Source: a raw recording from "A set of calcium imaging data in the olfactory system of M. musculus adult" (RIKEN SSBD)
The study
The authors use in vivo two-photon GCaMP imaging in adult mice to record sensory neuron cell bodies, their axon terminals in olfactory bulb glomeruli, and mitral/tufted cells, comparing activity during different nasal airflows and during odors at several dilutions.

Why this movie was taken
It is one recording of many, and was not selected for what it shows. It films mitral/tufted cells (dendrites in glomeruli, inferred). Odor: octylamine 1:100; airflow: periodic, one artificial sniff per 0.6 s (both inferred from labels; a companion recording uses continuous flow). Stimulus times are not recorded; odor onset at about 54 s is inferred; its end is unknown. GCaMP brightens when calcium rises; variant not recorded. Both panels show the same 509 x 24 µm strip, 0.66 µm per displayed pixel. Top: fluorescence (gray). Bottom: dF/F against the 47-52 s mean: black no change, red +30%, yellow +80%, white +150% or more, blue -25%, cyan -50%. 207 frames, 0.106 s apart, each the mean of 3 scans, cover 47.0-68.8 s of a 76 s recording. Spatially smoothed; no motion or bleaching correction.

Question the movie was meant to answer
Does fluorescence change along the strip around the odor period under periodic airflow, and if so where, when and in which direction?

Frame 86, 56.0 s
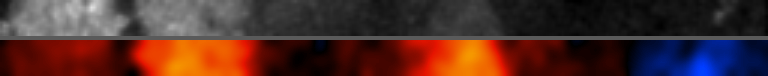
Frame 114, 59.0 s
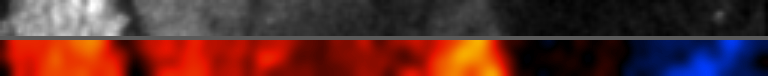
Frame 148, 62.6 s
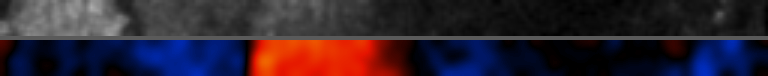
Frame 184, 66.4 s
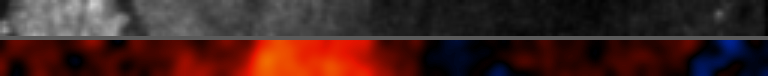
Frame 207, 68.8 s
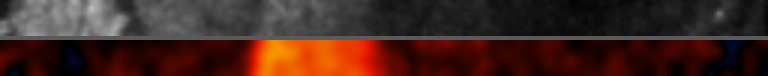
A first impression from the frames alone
Airflow-paced calcium bursts are several times larger after odor than before it, and fade over about 7 s. Seen: before odor the active glomerulus cycles by about ±15% with each artificial sniff. From 61.7 s it bursts to about +60% and then about +100%, and is still near +58% at the end. The neighbour reaches about +70%, against +10-20% before odor. From the notes: a second periodic recording repeats this, and continuous-airflow companions lack the bursts, so each burst needs an airflow pulse. Inference: recent odor may have raised the gain of mechanically driven input (sensory cilia, axon release or tuft excitability), or each pulse may deliver trace octylamine. The background describes neither, and an after-effect this large on airflow coding would matter for how odor history shapes sniff-driven input.

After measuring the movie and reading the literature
Airflow responses grow two- to three-fold after odor
In two of four odor-responsive patches of a mouse's smell center, signals locked to each artificial sniff were two to three times larger for several seconds after the odor response ended than before it, and leftover odor is at least as likely a cause as a change in sensitivity.

What cannot be tested here comes first. No record of odor or airflow exists, only one dilution and one field were available, and sensory axons were not filmed, so the cause remains open.

Mitral and tufted cells often follow the breathing rhythm without added odor, partly because sensory neurons respond to airflow. Here four glomerular patches (g1 to g4) were filmed while air was pulsed every 0.6 s and octylamine was given for about 6 s.

Before odor, the brighter patch g2 and dimmer patch g3 followed the pulses weakly, about 150 ms apart. All four responded strongly to odor. After the odor response one cycle was missing, then g3 burst with each pulse up to about +100%, against +12 to +20% before; g2 stayed suppressed for about 2 s and climbed to +70%. Averaged over several cycles the enlargement is 2.0 to 3.3 times in g3 and 1.7 to 2.4 times in g2, fading with time constants of 1.2 to 6.5 s. It occurs in 2 of 4 odor-responsive patches, in 2 of 2 periodic recordings. g1 and g4 are unchanged or reduced, and background modulation is not increased. Under continuous airflow, 0 of 2 recordings show bursts. Averaging of scans, smoothing, motion and display scaling do not produce this; the excerpt only hides the end of the fade.

Residual octylamine carried by each pulse, perhaps priming the airflow response, is my leading explanation at about one half. The spatial profile of the after-bursts in g3 lies more than halfway from the airflow profile to the odor profile in both recordings, so they are not simply the old airflow response scaled up. Selectivity could reflect affinity, and the delay in g2 could reflect adaptation.

A pure gain change is the main rival. The g2-g3 lag after odor (141 and 192 ms) matches the airflow lag (157 and 147 ms), not the odor lag (24 to 53 ms in all four recordings), and g3 shows no tonic activity under continuous flow. Neither point is decisive: weak odor may also arrive late, and steady air may wash out or adapt to a trace. g2 also shows a slow hump under continuous flow, so inhibition or rebound probably contributes there.

The nearest study I opened reports small post-odor transients under artificial inhalation and blames incomplete clearance. What I did not find in print is the size, the selectivity for two of four patches and the dependence on pulsed flow. The probable source paper could not be read and may plot these traces. An odor sensor at the nose, a clean air line after odor and lower dilutions would decide.

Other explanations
1) Pure gain in airflow-driven input, no odor left (about 33%). For: glomerulus selectivity in 2 of 4; g2-g3 lag of 141 and 192 ms after odor against 157 and 147 before and 24-53 during odor in all four recordings; pulses needed; g3 drifts earlier as it shrinks, while falling concentration would be expected to delay it. Against: the g3 spatial profile is mixed, not purely airflow-like; the two affected patches have the largest relative airflow modulation (11-19% vs 3-5%) but with four patches that ordering has a 1 in 6 chance, and in absolute gray units g1's airflow modulation (18-31) is not far below g3's (25-40) in movie 8, yet it falls afterwards.
2) Release from odor-evoked inhibition, or rebound (about 12% as sole cause). For: region x 680-720 is suppressed during odor and recovers over similar seconds; g2 has a slow +10 to +19% hump under continuous flow in 2 of 2, so part of the g2 effect needs no pulses. Against: no such hump in g3; g4 rises +14 to +16% late with no enlarged bursts.
3) Changed airflow after the valve closes (about 5%). A cycle is missing and the first bg bump is larger; bg amplitude afterwards is unchanged.
4) Processing. Averaging 3 scans and about 5.6 frames per cycle jitters single peaks but applies equally before and after; fits over whole cycles agree. Smoothing leaks light across borders by a few micrometers only. The excerpt stops at 68.8 s of 76 s, so full return is not seen. Motion shifts are about 0.3 px or less on average. Artefact as the source of the effect: under 1%.

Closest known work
Nearest: PMC6597857 (passages opened), artificial inhalation with M/T imaging in mice; small transients immediately after odor attributed to incomplete clearance of odorant. Same: after-odor inhalation transients. Left as new, if anything: the size (about 2-3 times the pre-odor airflow response), selectivity for 2 of 4 odor-responsive glomeruli, delayed growth in one, and absence under continuous flow in 2 of 2.
PMC8059884 (passages opened): glutamate onto M/T tufts can show prolonged increases returning slowly after odor offset; clearance discussed. Differs: those continue from the odor; here there is a gap or suppression, then enlarged airflow-locked bursts.
PMC3578271 (passages opened): offset responses in about 2% of glomerular regions, rebound in some inhibited juxtaglomerular cells. Differs: not enlarged airflow cycling in excited glomeruli.
PMC7378796 (passages opened): sniff-locked input and output, cites Iwata 2017; no post-odor gain in passages read.
PMC12506969 (passages opened): airflow aids odor perception; reverse direction.
PMC4585128 (opened; only the odor-delivery Methods passage seen, plus its abstract): responses habituate after 30 s odor; opposite sign, different test stimulus.
PMC3027679 (opened): only a reference-list match.

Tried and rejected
Motion or focus, clipping, repeated frames and color scaling as causes: rejected. General increase in airflow drive: bg ratio 0.8-0.9. Pure scaling of the pre-odor airflow response: not supported in space, since g3's post-odor profile is 0.57-0.61 odor-like in both recordings. Phase as a decisive test: not decisive, since weak odor should also arrive late and g3 drifts earlier by about 35 ms. 'Strongest airflow modulation predicts enlargement': weakened, n = 4 patches, and g1 is comparable in absolute units in movie 8. Other trials or dilutions: Oca_4 not available. One script returned no output and was rerun as a check.

